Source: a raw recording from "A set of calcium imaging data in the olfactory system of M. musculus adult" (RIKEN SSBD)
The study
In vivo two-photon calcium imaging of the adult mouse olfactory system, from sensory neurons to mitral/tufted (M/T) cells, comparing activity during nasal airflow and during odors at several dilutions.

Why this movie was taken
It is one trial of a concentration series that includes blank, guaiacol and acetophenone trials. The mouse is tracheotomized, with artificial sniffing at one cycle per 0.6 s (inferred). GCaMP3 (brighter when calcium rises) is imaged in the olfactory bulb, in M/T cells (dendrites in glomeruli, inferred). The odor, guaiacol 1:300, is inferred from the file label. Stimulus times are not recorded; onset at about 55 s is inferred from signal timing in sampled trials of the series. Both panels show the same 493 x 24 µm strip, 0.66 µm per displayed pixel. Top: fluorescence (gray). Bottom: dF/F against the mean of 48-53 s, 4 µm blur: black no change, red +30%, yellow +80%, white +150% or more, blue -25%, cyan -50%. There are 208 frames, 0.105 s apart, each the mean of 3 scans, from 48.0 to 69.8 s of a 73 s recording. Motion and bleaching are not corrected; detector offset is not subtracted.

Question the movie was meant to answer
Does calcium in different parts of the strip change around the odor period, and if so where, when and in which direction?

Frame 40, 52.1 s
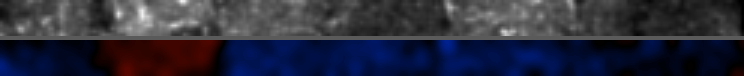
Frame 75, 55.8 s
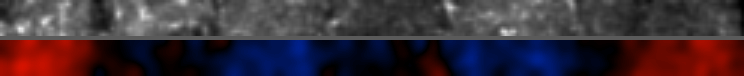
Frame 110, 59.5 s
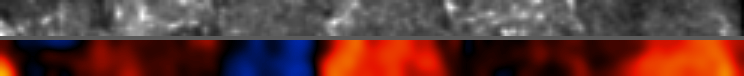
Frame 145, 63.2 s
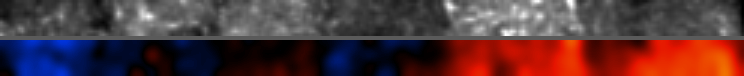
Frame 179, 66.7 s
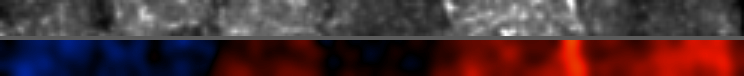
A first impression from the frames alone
The neighbor's depression does not scale with its presumed inhibitor, the middle patch. The neighbor is already at or below its mean at 56.0-56.6 s, when the middle patch has only begun to rise. Its depth at matching sniff phases then changes little while the middle patch grows toward 55%. Earlier notes add that the depression occurs at all three dilutions, but the middle patch's large rise only at 1:300. Together these weaken the reading that the middle patch inhibits its neighbor. Better candidates are inhibition from a sensitive glomerulus such as the dim end or one outside the strip, interneuron inhibition that saturates early, or guaiacol lowering tonic receptor input.

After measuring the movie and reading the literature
One glomerulus dims without its neighbor's strong response
In one mouse, a cluster of bulb output-cell dendrites dimmed in all three guaiacol trials, including the two in which the cluster beside it barely responded, so that neighbor's strong response is not needed for the dimming, but what causes it was not tested.

Each glomerulus of the olfactory bulb gathers input from one receptor type. In this tracheotomized mouse, artificial sniffing alone makes most patches of output-cell dendrites flicker every 0.6 s. Is one patch that dims during guaiacol inhibited by the adjacent middle patch?

The limits come first. There is one mouse and one trial per dilution. Without odor, the same patch in the blank wanders from about +5% to -4%, similar in size to the effect. Within the 1:300 trial the test is weak: added coupling of -0.15 goes undetected, though it could account for a dip of about 6%, and allowing for a time trend leaves -0.24±0.36. There the middle patch also starts 0.1-0.3 s before the dip. So this movie alone cannot acquit the middle patch.

The other dilutions carry the argument. The patch dims in 3 of 3 guaiacol trials, by 5.7, 9.7 and 5.7% at 1:300, 1:900 and 1:8100, and rises 4.2% in the one blank. The sign survives every baseline tried and holds in 6 of 6 sub-areas in each trial, with 1:8100 weakest. The middle patch averages +23, +2.5 and -2.4%. In 2 of 2 weaker trials the dip therefore appears without the middle patch's strong response. At 1:900 it deepens to 12.9% while the middle patch falls from +3.7 to +1.7%. The patch's sniff rhythm also shrinks in all three odor trials and not in the blank. Light spread, lateral motion and an indicator floor do not explain this; a small focus change is untested.

What is seen is a dissociation in one pair. The cause is not. I put about 85% on the middle patch's large response being unnecessary. Whether it adds inhibition at 1:300 cannot be told. The first reader's alternative, the dim end patch, fails the same scaling test across dilutions unless its effect saturates. Unseen glomeruli, early-saturating interneurons and reduced receptor drive remain, and separating them needs repeats, axon imaging and GABA block.

The finding is ordinary. Suppressed output glomeruli across concentrations are described in PMC11908152, which also reports suppression growing with field-averaged excitation. Strong lateral inhibition comes from few, scattered glomeruli, although another study found distance-dependent inhibition lasting under 50 ms, too brief to see here. The source paper could not be found or read, so whether it plots this trial is unknown.

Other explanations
1. P4 inhibits P3 in a graded way. Against: 2 of 2 weaker trials show equal or deeper dips with P4 near zero. For: P4 leads P3 slightly at 1:300, and weak coupling up to about -0.15 would be missed there. Main cause about 0.07.
2. The dim end (P6) inhibits P3. For: it responds at all dilutions, leads P3, and sniff levels correlate about -0.6 at 1:300 and -0.4 to -0.6 at 1:900. Against: the sign is positive at 1:8100, and it doubles (24, 39, 52%) while depth goes 5.7, 9.7, 5.7, so it must saturate early. About 0.15.
3. Inhibition from glomeruli outside the strip, or interneurons saturating early. Fits, but no test here can refute it. About 0.35.
4. Guaiacol reduces receptor-neuron drive. Fits the lower sniff modulation; needs axon imaging. About 0.25.
5. Inhibition plus direct excitation that grows with dose. Fits the shallower dip at 1:300 while P2, P4 and P5 ramp, but the dose differences are within drift. About 0.3, overlapping 2-4.
6. Drift, focus or optical artefact. For: the blank drifts about 5% either way without odor, so 1:8100 alone would not convince. Against: 3 of 3 odor trials in the same window, all sub-areas, recovery near odor-off, and the side facing P4 most negative, opposite to light spread. Axial focus is not testable. About 0.08.

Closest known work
NEAREST: PMC11908152 (passages read), two-photon imaging of M/T glomeruli in awake mice across concentrations. Same: glomeruli suppressed at all doses, or suppressed then excited. Differs: field-averaged suppression grows with averaged excitation; no test of one adjacent pair seen in the passages. Left as new: one adjacent pair in which dip and neighbor response dissociate across dilutions.
PMC6367436 (passages read): about 5% of surrounding spots strongly inhibit an M/T cell, scattered up to 1 mm. Same: a neighbor need not inhibit. Differs: light stimulation, electrophysiology.
PMC4801895 (passages read): distance-dependent hyperpolarization from nearby glomeruli, under 50 ms, in 5 of 14 cells. This cuts against treating neighbors as unimportant, and such brief effects would be invisible here.
PMC13116878 (passages read): basal glomerular activity depends on nasal airflow, the kind of signal reduced here; no P3-like odor test seen.
PMC7335155 (passages read): mixture antagonism in receptor neurons; bears on rival 4 but does not test this case.

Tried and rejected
- P4 as graded main cause: against it, 2 of 2 weaker trials. The within-1:300 regression is compatible but too weak to decide.
- P3 dipping before P4 at 1:300: not supported; P4 is slightly first.
- P3-P4 change correlation of -0.64 at 1:300: comes from the odor-off step; -0.18, -0.24, +0.22 without it.
- P6 as graded inhibitor: no dose scaling.
- P1 as inhibitor: changes correlate positively with P3 in 3 of 3 odor trials, suggesting shared airflow changes.
- Floor, light spread, lateral motion, duplicate frames: checks.
- Processing: averaging 3 scans (0.105 s) leaves about 6 samples per sniff and the 4 µm blur is far narrower than P3, so neither creates the dip. The cut at 48 s and the 48-53 s reference change its size but not its sign. The undecoded raw file was not available.
- Not runnable: repeat trials, axon imaging, GABA block, axial focus check, single-glomerulus stimulation. A further trial (_10) was refused.

